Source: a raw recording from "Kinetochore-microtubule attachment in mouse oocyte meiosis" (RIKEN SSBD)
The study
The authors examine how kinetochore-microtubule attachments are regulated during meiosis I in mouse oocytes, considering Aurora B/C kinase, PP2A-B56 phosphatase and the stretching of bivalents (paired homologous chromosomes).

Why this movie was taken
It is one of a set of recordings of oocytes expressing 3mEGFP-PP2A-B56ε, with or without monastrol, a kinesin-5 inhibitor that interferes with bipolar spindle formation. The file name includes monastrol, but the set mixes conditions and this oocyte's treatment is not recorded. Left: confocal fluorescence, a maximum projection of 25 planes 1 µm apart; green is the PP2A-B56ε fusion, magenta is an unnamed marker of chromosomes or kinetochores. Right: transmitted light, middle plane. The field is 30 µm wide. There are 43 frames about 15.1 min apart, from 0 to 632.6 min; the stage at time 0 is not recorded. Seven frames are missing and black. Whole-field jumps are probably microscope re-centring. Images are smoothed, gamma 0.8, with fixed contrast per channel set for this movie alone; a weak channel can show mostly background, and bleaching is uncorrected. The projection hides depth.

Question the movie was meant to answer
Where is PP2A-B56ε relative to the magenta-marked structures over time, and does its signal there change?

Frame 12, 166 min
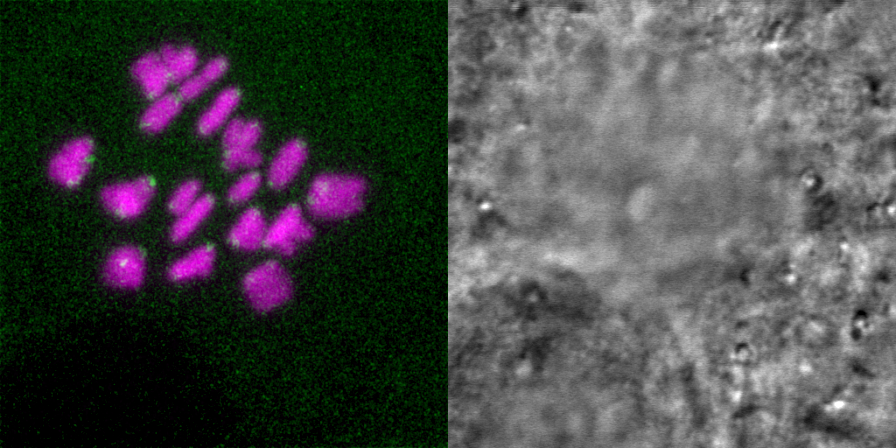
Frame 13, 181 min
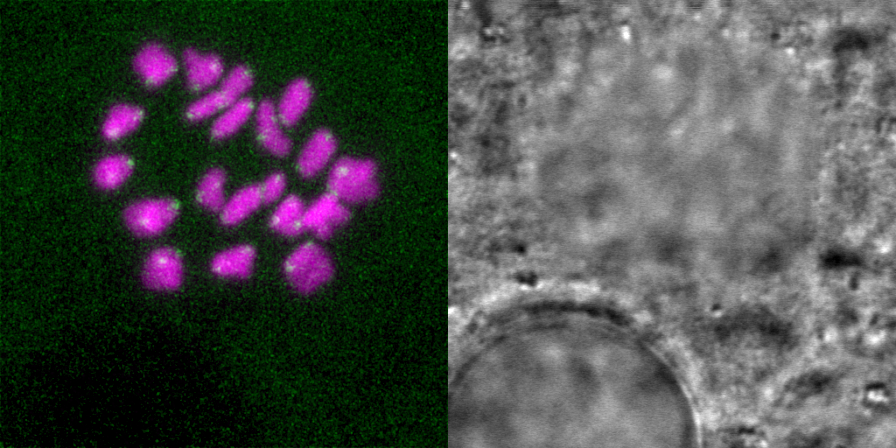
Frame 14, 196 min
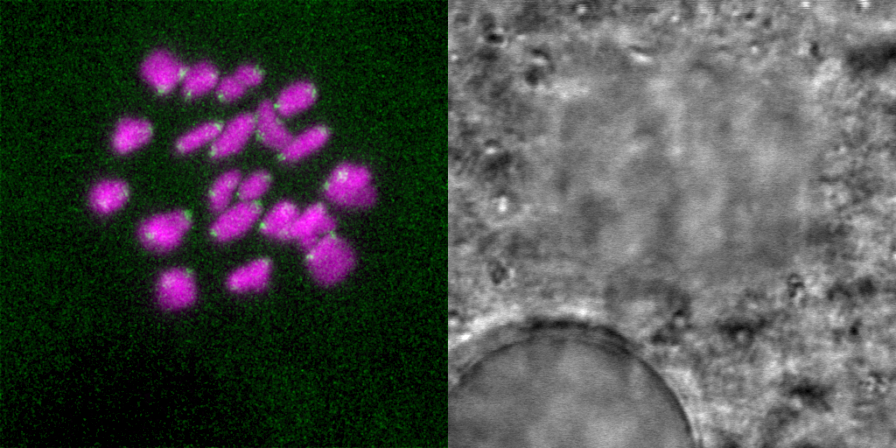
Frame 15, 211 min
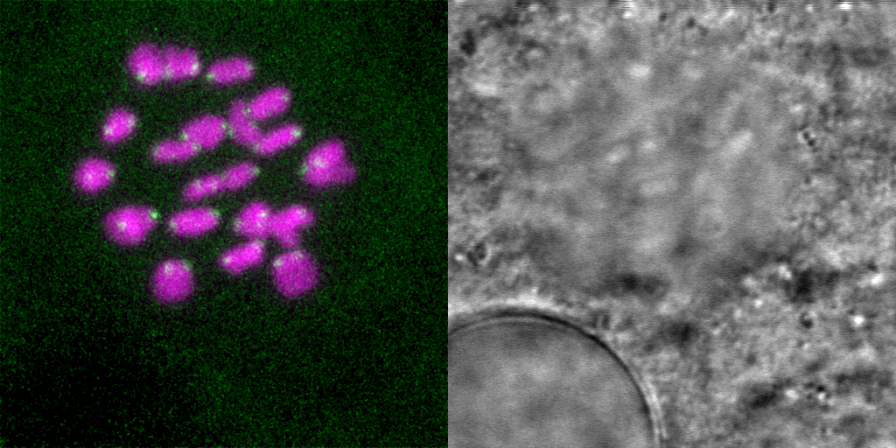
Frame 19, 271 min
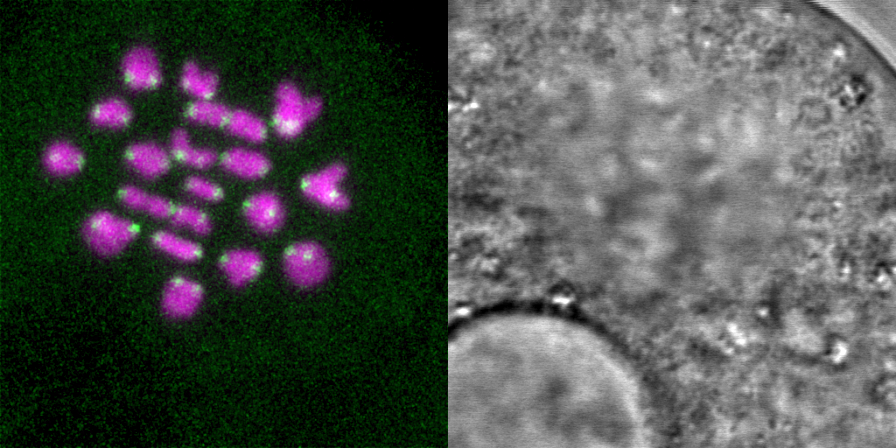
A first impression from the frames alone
Bivalent axes turn through tens of degrees while bivalent positions barely rotate, so this is not rigid spindle rotation. This revises notes 7 and 8, which read the turning as a spindle rotating with its chromosomes. By eye, the parallel rods turn in one direction by roughly 60° between 181 and 271 min. Over the same period the four edge bivalents keep the same arc, and the large round bivalent keeps its place relative to them to within about 10°. The two small central rods go from side by side at 196 min to nearly end to end at 211 min because each turns about its own centre, while the line joining them hardly turns. Rigid rotation cannot do that. Inference: the attachment axis, and so the unseen poles, may migrate around a nearly round microtubule mass while chromosomes hold their places on it. Many bivalents would then be re-aimed together without losing opposite-end orientation. Poles of a mouse oocyte spindle lack centrosomes, so a wandering pole axis before elongation is plausible, but the background does not describe it. Tilt in depth could contribute.

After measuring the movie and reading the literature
Chromosome pairs re-aim together without orbiting in projection
In one mouse egg cell of the four examined, all 20 chromosome pairs swung their end-to-end axes by about 55 degrees in the flattened image over 1.75 hours, while the group as a whole hardly turned in that plane; a tipping of the spindle in depth, which flattened images hide, could explain part of this.

The tests that would decide the cause, 3D positions from the original stack and a tubulin or pole marker, cannot be run on these projected images. What follows is one oocyte of four, with treatment unrecorded.

During prometaphase of meiosis I the 20 bivalents lie in a roughly round group about 16 µm across, with pairs of PP2A-B56ε foci at opposite ends. I followed every bivalent and both its foci from 181 to 286 min, frame 18 being missing. The axes are strikingly parallel (spread 5-8 deg after the first frame). Their median goes from 38 deg at 181 min to 0 deg at 241 min and -14 deg at 286 min, with 20 of 20 turning the same way overall, though not in every step. The chromatin channel alone, without manual marks, gives the same turn.

The positions do not follow. The best in-plane rotation of the centres is +1 deg over the first hour and +6 deg over the whole interval, with limits that include zero. Lines joining bivalents turn by a median of +0.7 deg in that hour while axes turn by -38 deg. An imposed -38 deg rotation is recovered by the same measurement. Rotation of spindle and chromosomes within the image plane is therefore rejected.

The bivalents do not hold their places, however: they move 2.0 µm rms in an hour, and steps are about as large when the axis is steady as when it turns. Two central rods swap arrangement as described at 196-211 min, but the line between them later turns 64 deg more, opposite to the axes.

That poles migrate round a round microtubule mass is inferred. The projection could produce the contrast if the spindle tips in depth. Against tipping: a flat tipping belt does not predict the displacements, and a rigid roll over the full interval fits no better than random shuffling. For tipping: over 196-241 min a rigid roll beats random steps, marginally so against turned real paths; foci distances shorten midway and recover; and late movement correlates with brightness, a weak depth proxy. Part of the turn may thus be tipping.

No comparable turn appears in the other three movies, where centres were not tracked; L6 keeps its axis, L4 is weakly ordered and L16 has no shared axis.

The abstract does not mention this; the paper was unavailable. The nearest paper opened, PMC12457643, describes the round early spindle and movement along its surface; single-bivalent rotation is also known. What remains new is the measured contrast between axes and positions.

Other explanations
1. Rigid in-plane rotation: rejected, <2%.

2. Rigid 3D tipping about an axis near the image plane, plus jitter: about 20% as the main cause. The projection could produce the observation this way. For: 14-17 fit ratio 0.66, close to simulations with 35-60 deg tilt and 0.6 µm jitter (0.64-0.69); mid-interval shortening of foci distance; late correlation of brightness with movement. Against: full-interval ratio 0.78 where simulations gave 0.51-0.63 with 0.4-0.6 µm jitter; flat-belt version fails. Larger real jitter or an identity error across frame 18 would weaken these.

3. Very steep spindle axis, so a small 3D nod looks like a large turn; overlaps rival 2. At 70-80 deg tilt a 13-20 nod of only 9-18 deg is needed and centres should barely respond, so centres cannot exclude it. Against: projected foci reach 3.9 µm and rods 3-4 µm, close to rods in L6 (about 3-4.8 µm, few rods); steep tilt would imply implausibly long bivalents (inference).

4. Identity swaps: unlikely for 13-17, with all 20 accounted for; possible for a few across 17-19. The median axis angle does not need identities.

5. Camera or oocyte rotation in the plane: would turn centres too; droplet stays at lower left. Rejected.

6. Each bivalent turning independently: disfavoured, because 20/20 turned the same way net and stayed parallel within 5-8 deg.

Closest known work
Nearest opened: PMC12457643 (keyword passages): mouse meiosis I begins with an apolar spherical spindle; chromosomes congress along its surface to a prometaphase belt before elongation. Same: round spindle, chromosomes moving on its surface. Differs: no turning of a shared bivalent axis relative to positions in the passages read; it defines the spindle axis from PCA of chromosome positions, which would miss such a difference. Left as new: the measured contrast between axis turn and centre rotation, in one oocyte.

PMC6063951 (opened): one marked bivalent in F1 hybrid oocytes rotates relative to the spindle axis, requiring Aurora kinase. Same: reorientation in prometaphase I. Differs: single-bivalent flips, not all 20 axes together.

PMC11423871 (opened): MII spindles often rotate by several degrees and are registered to the spindle frame. Same: whole-spindle rotation is routine. Differs: MII, small, treated as rigid.

PMC7253481 (opened by keyword): bipolarization in mouse oocytes; only references returned. PMC4501430 and PMC5797964 (not opened; abstracts): MTOC sorting and inside-out assembly, making late pole definition expected.

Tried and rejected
Automatic watershed identities: touching bivalents merged or split, so tracking was by hand. Two-view affine epipolar test: residuals small (0.24-0.28 µm for single steps, compatible with rigid motion), but two views are too flexible and only a permutation null was used; not relied on. Multi-view rigid fits compared with random-step and turned-path nulls, with positive controls; no power when the axis lies in the image plane (tilt 0 controls 0.70-0.73). Letting axes and centres rotate separately lowered residuals only modestly (13-20: centres 0.88 to 0.79 µm, axes 0.40 to 0.36 µm), so it does not demand decoupling. Brightness as a depth proxy: fitted depth rho 0.38, p=0.10; brightness against movement rho 0.40-0.49 in 17-20 but 0.07-0.29 over 13-20; inconclusive, leaning to a roll late on. Displacement anisotropy expected from a roll: not significant 13-17 and 13-20 (p=0.08, 0.60), mild in 14-15 and 15-16 (p=0.01, 0.04). In-plane rotation of centres differs from zero in some steps, always small: +4.5 deg (13-14), +7.9 (17-19), -2.8 (19-20). Central bivalents alone: +7.9 deg (13-17), +20.7 deg (13-20), opposite to the axes. The long direction of the group changes (extent along/across the axis 0.85 to 1.17), also not following the axis.

